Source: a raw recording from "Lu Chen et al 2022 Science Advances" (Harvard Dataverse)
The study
Six awake, head-fixed mice were imaged with a miniscope and a behaviour camera while air, heat or von Frey filament stimuli were applied to the face, with whiskers intact or trimmed off. Other mice had fibre photometry. The authors' code scores stimuli, whisking and wiping.

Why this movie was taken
It is one of the miniscope sessions, an unselected excerpt that may be uneventful. C57 mouse c2h5, on a wheel, whiskers intact; innocuous hand-delivered air puffs (up to 1 s) to the whisker pad every 20-30 s. Puff times were not deposited; a tool or fingertip may enter the camera view. One-photon imaging of synapsin-GCaMP6f, layer 2/3 barrel cortex, around the C2 barrel. Large left panel: local dF/F, brighter = more calcium, smoothed, broad background changes subtracted (black = each pixel's 30th percentile, white = +8.7%); vessel outlines there can come from motion or blood volume. Top right: raw fluorescence, half size. Bottom right: mouse camera. Brain panels are rigidly motion-corrected; contrast is fixed. 160 frames, 0.2 s each (mean of 4 at 20 Hz), 117.0-149.0 s of a 12-min recording. Whisk cycles are not resolved; camera-brain sync is approximate, so sub-second lags are unreliable. Pixel size unknown.

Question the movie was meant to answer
Does calcium activity in this field change over the session, where and when, and does any change accompany visible stimulation or movement of the mouse?

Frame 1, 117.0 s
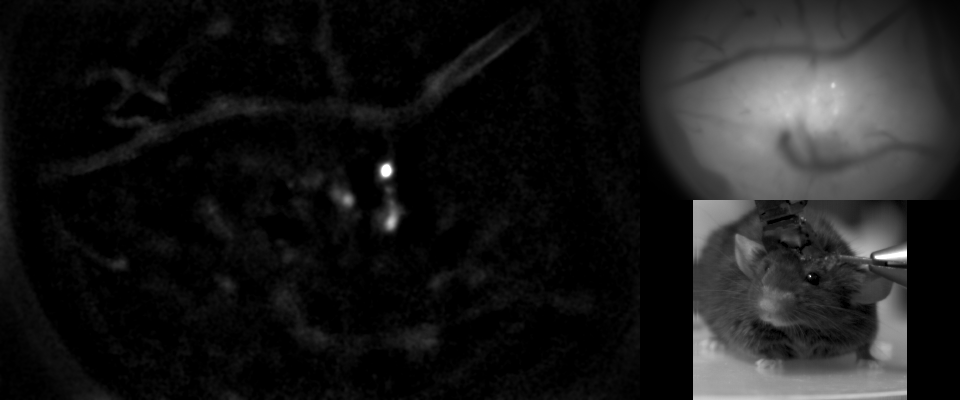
The neurons here lie in layer 2/3 of barrel cortex, the part of the somatosensory map serving the whiskers around C2. When a whisker bends, trigeminal afferents fire, and the signal passes through brainstem and thalamus to layer 4, which drives layer 2/3. Pyramidal cells there usually fire sparsely, held down by local inhibition, and their activity also depends on whisking and arousal. Synapsin-driven GCaMP6f reports the calcium that enters as neurons spike, and it decays over a few tenths of a second, so brightness follows recent firing rather than single spikes. The experiment asks how this population responds to harmless air puffs on intact whiskers.

At this moment the network is mostly quiet, with activity confined to a small central cluster: one compact, strongly active focus, probably a single neuron, with two weaker ones nearby. They match bright points in the raw image, which supports a cellular origin, although scattered light could merge neighbouring cells. The faint vessel outlines more likely reflect blood volume or slight brain motion than spiking. The mouse sits with its eye open and forepaws down, and no stimulus tool is near its whiskers; the metal beside its head appears to be the fixation clamp. This firing is therefore probably spontaneous or self-generated, though a recent puff cannot be excluded.

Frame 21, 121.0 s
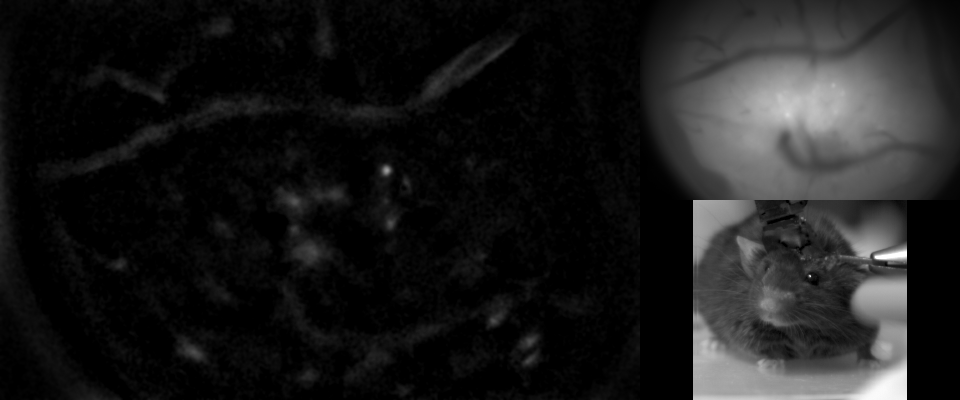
Over these four seconds the active population turns over, but total activity stays sparse. The dominant central neuron fades steadily to a weak point, along with the focus below it. GCaMP6f alone would decay within about a second, so that cell's firing probably tapered rather than stopped abruptly. Meanwhile the cluster's third focus peaks at about 118.0 s, a separate neuron across a gap from the cluster brightens around 118.4-119.6 s, and scattered peripheral cells flicker on and off, as expected when layer 2/3 neurons fire brief, largely independent bursts.

From about 120.4 s the pattern changes: a broader, dimmer patch appears between that neuron and the fading cluster, suggesting that several neighbouring neurons or their processes became weakly active, and more peripheral cells light up. The experimenter's hand first enters at 119.8 s, and a pale, blunt tool or gloved finger reappears at 120.4 s and is beside the face by 120.6 s. The whiskers fan out over the same second. The mouse may therefore be seeing or sensing the approach, so whisking or rising arousal could drive the patch. Slight brain movement may contribute to the changing vessel outlines. No puff can be seen and the eye stays open, so a stimulus response is not established.

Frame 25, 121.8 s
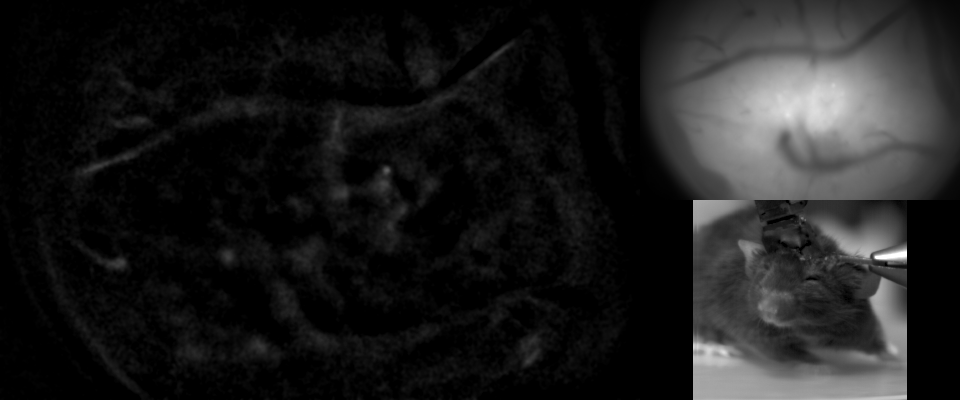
The mouse reacts abruptly, most likely to an air puff, and the whole imaged field of barrel cortex then brightens. Between 121.0 and 121.2 s its open eye shuts, its whiskers are lost to blur and its body begins to lurch, while the pale object, evidently the experimenter's gloved hand or puffer, is beside its face. The object is gone by 121.8 s, yet the eye stays closed and the body keeps shifting. Eye closure with whole-body movement fits a trigeminal blink and startle or avoidance response, pathways that run through the brainstem without needing cortex.

Raw fluorescence, steady until 121.4 s, starts up at 121.6 s and by 121.8 s is about 15% above its level before the reaction, in every region including the vessels. A rise this fast and uniform fits diffuse calcium, from neuropil and out-of-focus neurons, better than blood volume; the hand has already left, so reflected light is unlikely. The local map subtracts such a change, which is why it shows only one neuron beside the cluster brightening at 121.2 s and the central focus dimming. The rise trails the blink by about half a second, but panel synchrony is too loose to interpret that. Paired vessel edges at 121.8 s indicate brain movement, so cell-level changes in that frame are unreliable.

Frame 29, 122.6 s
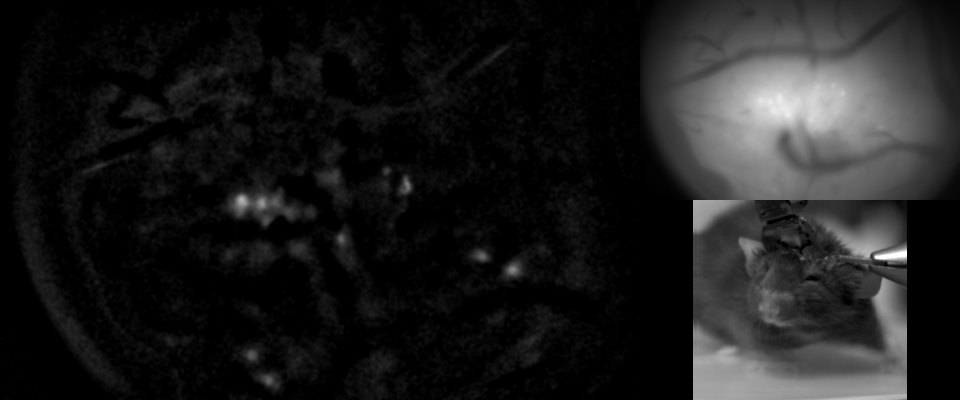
Layer 2/3 is now recruiting several separate groups of neurons while the field-wide signal that followed the flinch crests and becomes local. Diffuse raw fluorescence peaks at 122.0 s and then falls back over much of the field, but it keeps climbing on the side where a row of cells lights up, reaching roughly a fifth above its resting level by 122.6 s. Regional synaptic drive and neuropil calcium probably outlast the global pulse there.

Two foci light up across the gap from the central cluster at 122.2 s. By 122.4 s they belong to a row of about four, and by 122.6 s the end farthest from the cluster is brightest while the first-lit end has dimmed. A pair on the opposite side of the field rises over the same frames, and another pair brightens from 122.4 s. Their staggered timing, and the matching bright points in the raw image around the row, favour spiking cells over brain movement, although focus changes could contribute.

The mouse swings its forepaws back under its body, plants them by 122.4 s, then blurs them again as if stepping. The cells follow the flinch by about a second in these panels, though loose synchrony makes the true delay uncertain. Self-generated whisker input, locomotion or arousal could drive them, and a delayed sensory response remains possible.

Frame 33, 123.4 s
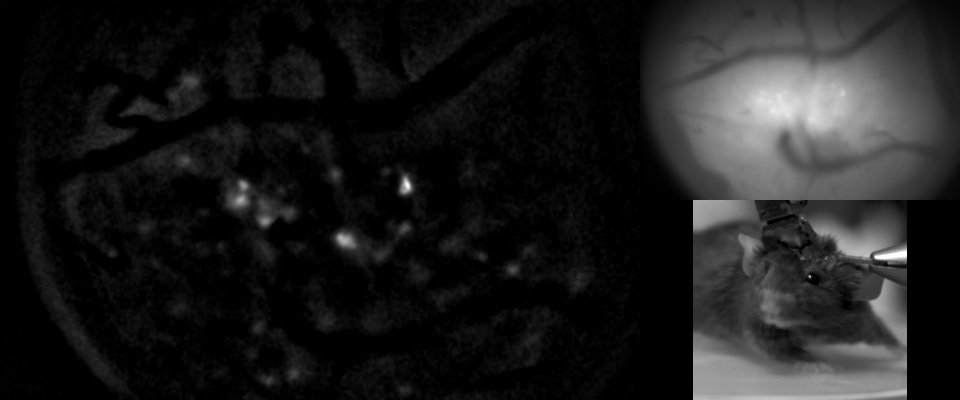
Layer 2/3 activity continues after the flinch, but the neurons carrying it change. The pair across the field and the peripheral pair fade, while a compact focus beyond the first-lit end of the row strengthens from 122.8 s. Another beyond it, close to the original cluster, brightens by 123.0 s and stays strong, and the far end of the row also remains active. Because these foci hold their positions for several frames, renewed or continuing spiking explains them better than brain motion. Diffuse fluorescence also stays high, most of all around the row.

The mouse reopens its eye between 122.6 and 123.0 s and plants a forepaw, ending the protective blink and settling its posture. Cortical firing thus outlasts the overt reaction, probably supported by arousal or unresolved whisking.

Surface vessels darken progressively into continuous outlines. Relative to the tissue beside them they lose up to about 2% of their brightness, beginning near 122.4 s and lowest at about 123.4 s. The diffuse calcium signal jumped more than half a second before this decline began and barely altered vessel contrast then, so brighter neuropil does not explain it. Increased blood volume absorbing more light fits the delay, although a slow focus shift is not excluded.

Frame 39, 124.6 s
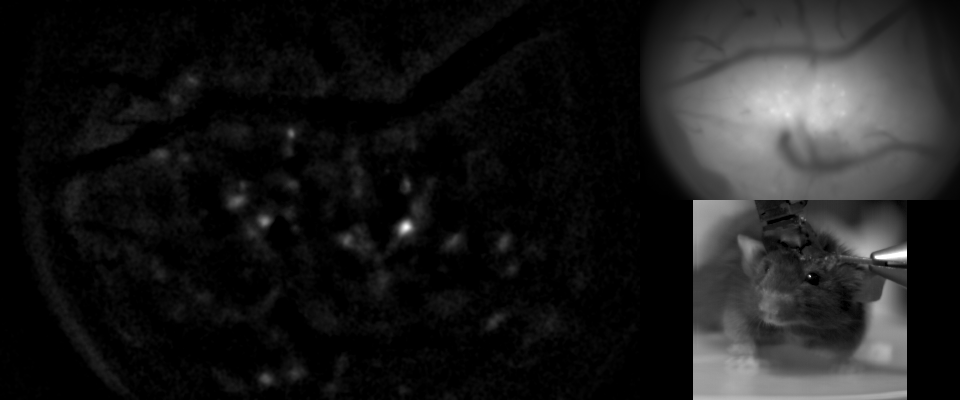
The mouse is now stepping, and layer 2/3 stays active while the neurons carrying the signal change again. The neuron brightest at 123.4 s fades over about a second, as do the cells of the row, one of which peaks briefly around 123.8-124.0 s. A dim neighbour of the first cell strengthens from about 124.2 s and dominates by 124.6 s, and another small focus near the large vessel appears at 124.0 s and persists. These offset rises and falls in fixed places fit sequential firing of different cells better than brain motion.

The forepaws swing and replant repeatedly and the trunk shifts, while the eye stays open and no tool is near the face. Locomotion, with its usual arousal and whisking, is therefore a likelier current drive than a new puff; in other mice, layer 2/3 of barrel cortex becomes more active during running even without touch (PMC6565743).

Diffuse fluorescence holds up until about 124.2 s and only then begins to fall, whereas the vessels start to regain contrast with the tissue from 123.6 s. Vessel contrast is therefore not simply following neuropil calcium; recovering blood volume fits better, though residual focus change could contribute.

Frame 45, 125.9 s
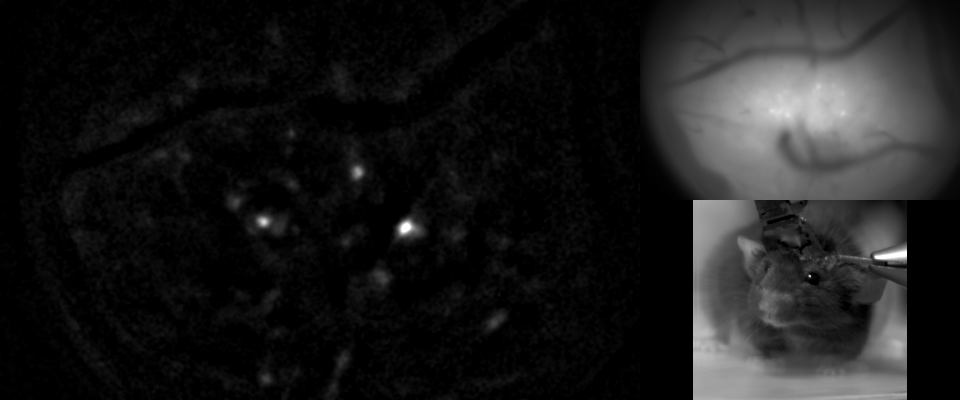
Layer 2/3 activity is narrowing to a few persistently active neurons, although the mouse keeps running or stepping. The neuron that became dominant at 124.6 s stays bright through 125.9 s, longer than GCaMP6f decay alone would explain, so it is probably still firing. A cell of the row that lit up after the flinch also persists. Between them, a neuron nearer the large vessel emerges from a diffuse streak at 124.8 s, is compact by 125.1 s and remains active. A peripheral focus peaks around 125.1-125.5 s, then weakens, while several dim cells beyond the dominant neuron fade. Discrete points in the raw image support a cellular origin for the brightest signals.

The trunk swings and the forepaws lift and replant throughout, with the eye open and no tool near the face. Locomotion therefore does not keep the wider group active, although diffuse fluorescence over the whole field remains above its resting level. Waning arousal after the flinch, changing whisker input or local inhibition could be selecting these cells; the movie cannot separate them.

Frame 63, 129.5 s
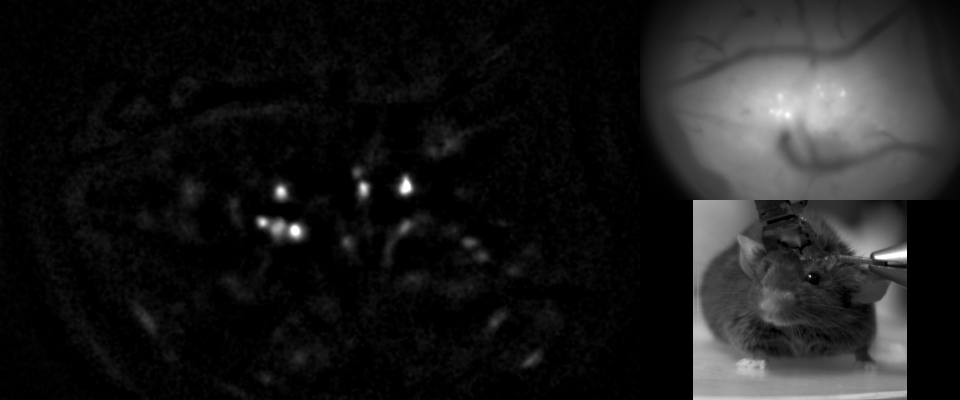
Layer 2/3 passes its activity to a different combination of neurons as the mouse appears to stop stepping. The formerly dominant neuron declines gradually from about 126.7 s and is weak by 129.5 s. The cell nearer the large vessel peaks around 127 s and fades by 128.9 s, while the row across the gap from the original cluster stays active and two of its cells surge together at 128.5 s. From 128.5 s a neuron beside the original cluster, last bright at about 123.2 s, lights up again, along with a dimmer pair farther out. By 129.5 s it is joined by a cell beside the fading vessel-side neuron, one above the row, and the row's inner member, which brightens strongly. Several of these cells have fired before, so the network is reusing members in new groupings.

The forepaws, still blurring at 128.3 s, are planted in the same place at 128.9 and 129.5 s, with the eye open and no tool near the face. Recruitment therefore probably reflects a change in whisking, posture or inhibition at the stop rather than a puff. Bright raw points support spiking cells, but vessel contrast also changes, so a focus shift may exaggerate their synchrony; the curved streaks probably trace vessel edges.

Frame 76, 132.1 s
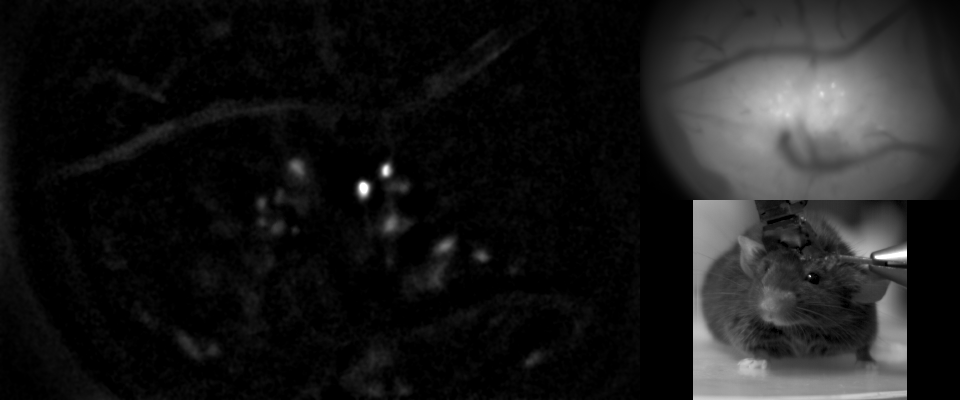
The cell group active at 129.5 s falls quiet together, and within about two seconds layer 2/3 returns to neurons of the original cluster. The row, the cell above it and the brightest neuron across the gap all dim through 130.7 s and are weak by 131.3 s. This is slower than GCaMP6f decay alone, so their firing probably tapered as a shared drive waned.

The mouse then partly closes its eye at 130.7 s and reopens it within about half a second, although its forepaws stay planted and no tool approaches. Between 131.3 and 131.7 s, two compact neurons surge and stay strong at 132.1 s. One was already moderately active at 129.5 s. The other is the cell that dominated at 117.0 s, dark through most of the stepping and only faint at 131.3 s. The focus below it also rejoins by 131.7 s, and an elongated focus farther out brightens, probably neuropil or out-of-focus cells. The row does not rejoin, which argues against a uniform focus change.

The blink suggests a brief shift in arousal, facial movement or sensory input from the eye and face, any of which could have triggered this burst; unresolved whisking or spontaneous network activity remain possible. The large vessel turns relatively bright, consistent with falling blood volume or dimmer surrounding neuropil.

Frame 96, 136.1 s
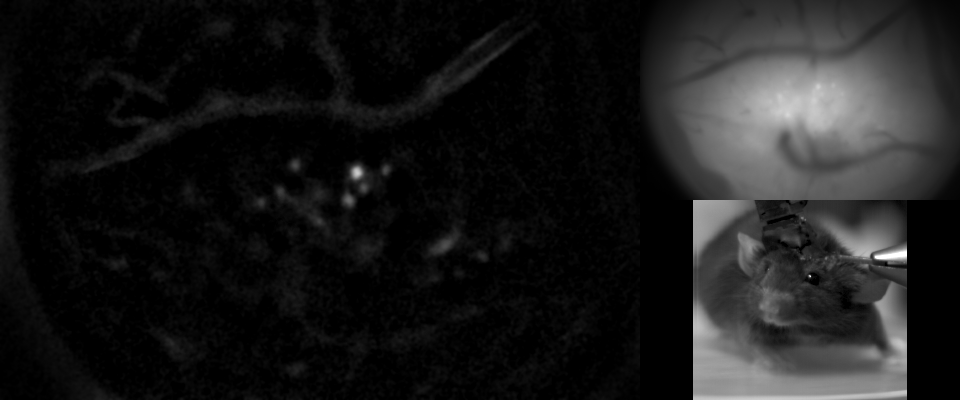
Layer 2/3 first winds down while the mouse stays still, then begins to recruit cells as movement resumes. At 132.7 s the two surging neurons are joined by diffuse patches and a compact cell farther out. Most of these patches fade by 134.1 s, and the pair declines, with brief partial recoveries, until 135.5 s. This decline is too slow for GCaMP6f decay alone, so their firing probably tapered. The vessel-side neuron last active around 127 s reappears beside the pair at 134.1 s, and a cell above the row brightens briefly at 134.7 s, so individual cells still fire as the wider group quiets. Diffuse fluorescence over the whole field sinks too, reaching its lowest level of the movie so far at 135.5-135.7 s.

The body and forepaws blur from 135.3 s, and by 136.1 s the trunk has swung and the mouse appears to be stepping, with its eye open and no tool visible. The diffuse signal turns upward from 135.9 s. By 136.1 s the vessel-side neuron has surged and one of the weaker foci from 117.0 s is active again, while the formerly dominant cell is dim. That selective change favours spiking over brain motion; locomotion, whisking or arousal probably contributes. The brighter vessels during the quiet phase fit dimmer surrounding neuropil or reduced blood volume.

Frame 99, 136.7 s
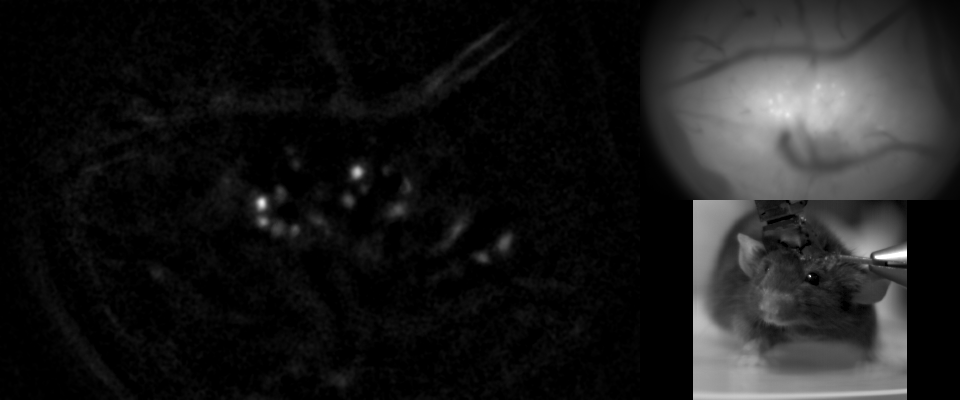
Layer 2/3 now becomes more active across the whole field as stepping takes hold, and it recruits the row across the gap again. Diffuse raw fluorescence climbs about 5% between 136.1 and 136.7 s, as after the flinch but more gradually, with no tool near the face. Running and its accompanying whisking raise layer 2/3 activity in other mice even without touch (PMC6565743), so locomotor drive fits better than a puff.

The neuron that had surged by 136.1 s stays bright, while across the gap a previously faint cell of the row rises at 136.3 s and by 136.5 s is strongly active with about four close neighbours, several of which had fired during the earlier run. The group persists at 136.7 s, and its brightest members match points that become clearer in the raw image. On the other side of the surged neuron, more distant foci also strengthen by 136.5 s. Its small side neighbour and the cell nearer the vessel instead fade, so the change is selective and probably reflects spiking.

The mouse replants a forepaw at 136.3 s, then swings its limbs and trunk again, with its eye open. The large vessel loses contrast, fitting rising neuropil calcium or blood volume, although its shifting edges and new curved streaks suggest some brain movement, which may exaggerate the synchrony.

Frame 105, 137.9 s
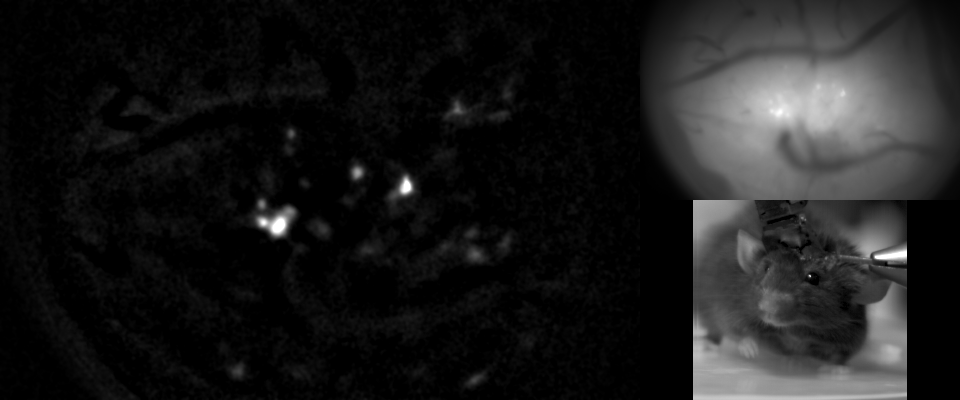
Layer 2/3 keeps firing as the mouse runs, but the strongest activity moves to different cells within the groups already recruited. In the group across the gap, the first-lit neuron weakens after 136.9 s while its close neighbour climbs and dominates from 137.3 to 137.9 s. On the other side, the neuron that had surged by 136.1 s dims as a cell farther out, faint at 136.7 s, becomes very bright by 137.3 s and stays so. Each matches a point in the raw image. Opposite changes in adjacent cells favour spiking over brain motion, perhaps through changing whisker input and local inhibition.

Weaker foci appear near the large vessel and at the field's edge from about 137.3 s, while the earlier distant pair fades.

The trunk swings and the paws replant repeatedly, with the eye open and no tool near the face, so locomotor arousal remains likelier than a puff. The vessels darken about two seconds after movement began, as after the flinch. Diffuse fluorescence had already levelled off by 136.7 s, so brighter neuropil explains this poorly; increased blood volume fits the delay, though a focus shift could contribute.

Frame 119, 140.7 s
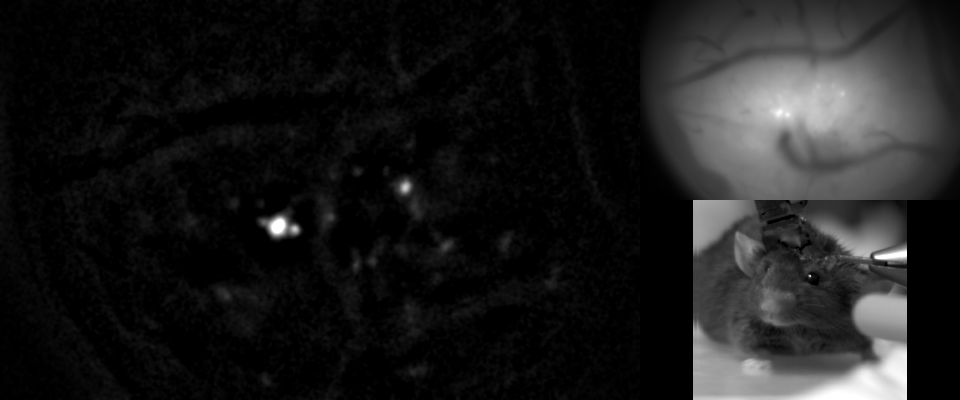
Layer 2/3 activity contracts to a few persistent neurons as running gives way to a pause, and the next puff is probably imminent. The neuron dominating the group across the gap stays very bright to 140.7 s, well beyond GCaMP6f decay, so it is still firing; its neighbours on one side fade while one on the other emerges from 138.9 s. The bright cell opposite holds until about 139.3 s, then dims. The neuron that surged at 136.1 s is already weak by 138.9 s, and the foci near the large vessel are nearly gone by 140.3 s.

Much of this narrowing begins while the mouse is still stepping, so stopping alone cannot explain it; local inhibition or changing whisker input may contribute. Diffuse fluorescence stays level throughout, so the field keeps its running-related signal while fewer cells stand out. Vessel contrast peaks around 138.9-139.3 s and then weakens slightly, which fits blood volume or focus better than a change in neuropil.

The forepaw stays planted from 140.3 s, and the experimenter's gloved finger or puffer enters at 140.5 s and is beside the face by 140.7 s, about 20 s after its last visit. The eye remains open without a flinch or new cortical burst, so no response is evident yet.

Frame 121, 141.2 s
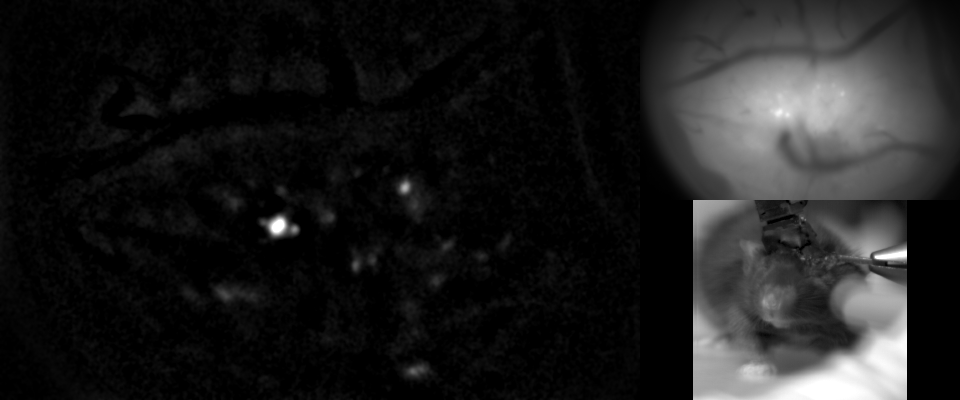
The mouse makes its second defensive reaction, most likely to a puff or to the puffer advancing on its whiskers. Its eye narrows almost to closure at 140.9 s, while the forepaw is still planted, and by 141.2 s the ear, face and trunk blur in a whole-body flinch. This order fits a fast brainstem blink followed by slower avoidance movement, as in the first reaction.

Layer 2/3 responds weakly and in scattered places. A diffuse patch across the gap and a distant focus brighten from 140.9 s, and a small pair between the main groups strengthens slightly. The dominant neuron was firing before the stimulus. It sits at the ceiling of the local map, which could hide an increase, but in the raw image it eases slightly from about 140.5 s, so no added response is seen.

Diffuse raw fluorescence has not risen by 141.2 s. In the first reaction it followed the blink by about half a second in these panels, so its absence here does not yet mean that cortex failed to respond. The large vessel and its branches darken slightly within 0.2-0.4 s. That is too fast for a typical blood-volume response and cannot be rising neuropil while the field is flat, so a focus shift during the flinch is the likeliest cause.

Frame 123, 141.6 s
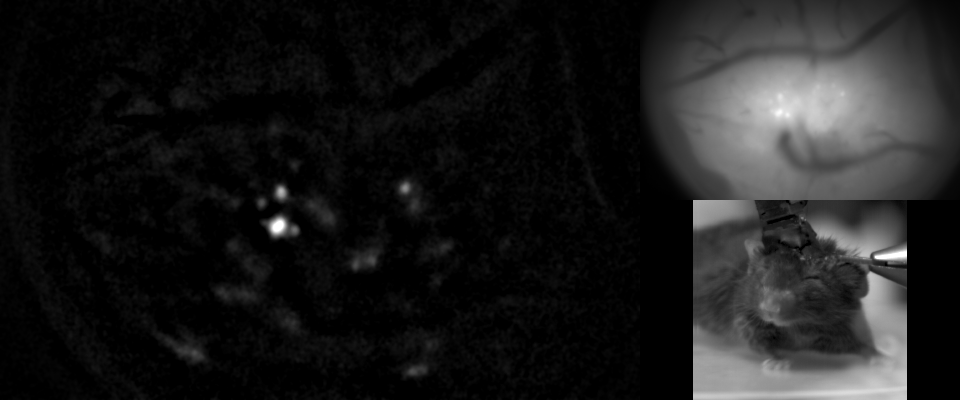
Layer 2/3 now recruits a few neurons during the defensive reaction, and a diffuse rise is just beginning across the field. Raw fluorescence, flat at 141.2 s, is about 3% higher at 141.6 s, the same order of events as in the first reaction: blink, flinch, then diffuse signal. Beside the persistently firing dominant neuron, a cell that was nearly silent at 141.2 s appears at 141.4 s and is bright by 141.6 s, when a smaller neighbour joins it. The pair between the main groups strengthens into a broader focus, while the bright cell opposite weakens slightly. This selective change favours spiking, driven by whisker input, movement or arousal, which cannot be separated here. The elongated patches toward the field's edge are less certain, as brain movement could produce them.

The mouse keeps its eye shut through 141.6 s, although the gloved finger or puffer is gone by then, and its trunk has swung to a new position. As in the first reaction, the blink outlasts the visible stimulus.

Vessel contrast is already weakening although the diffuse signal is starting to rise, which again points to a brief focus shift during the flinch.

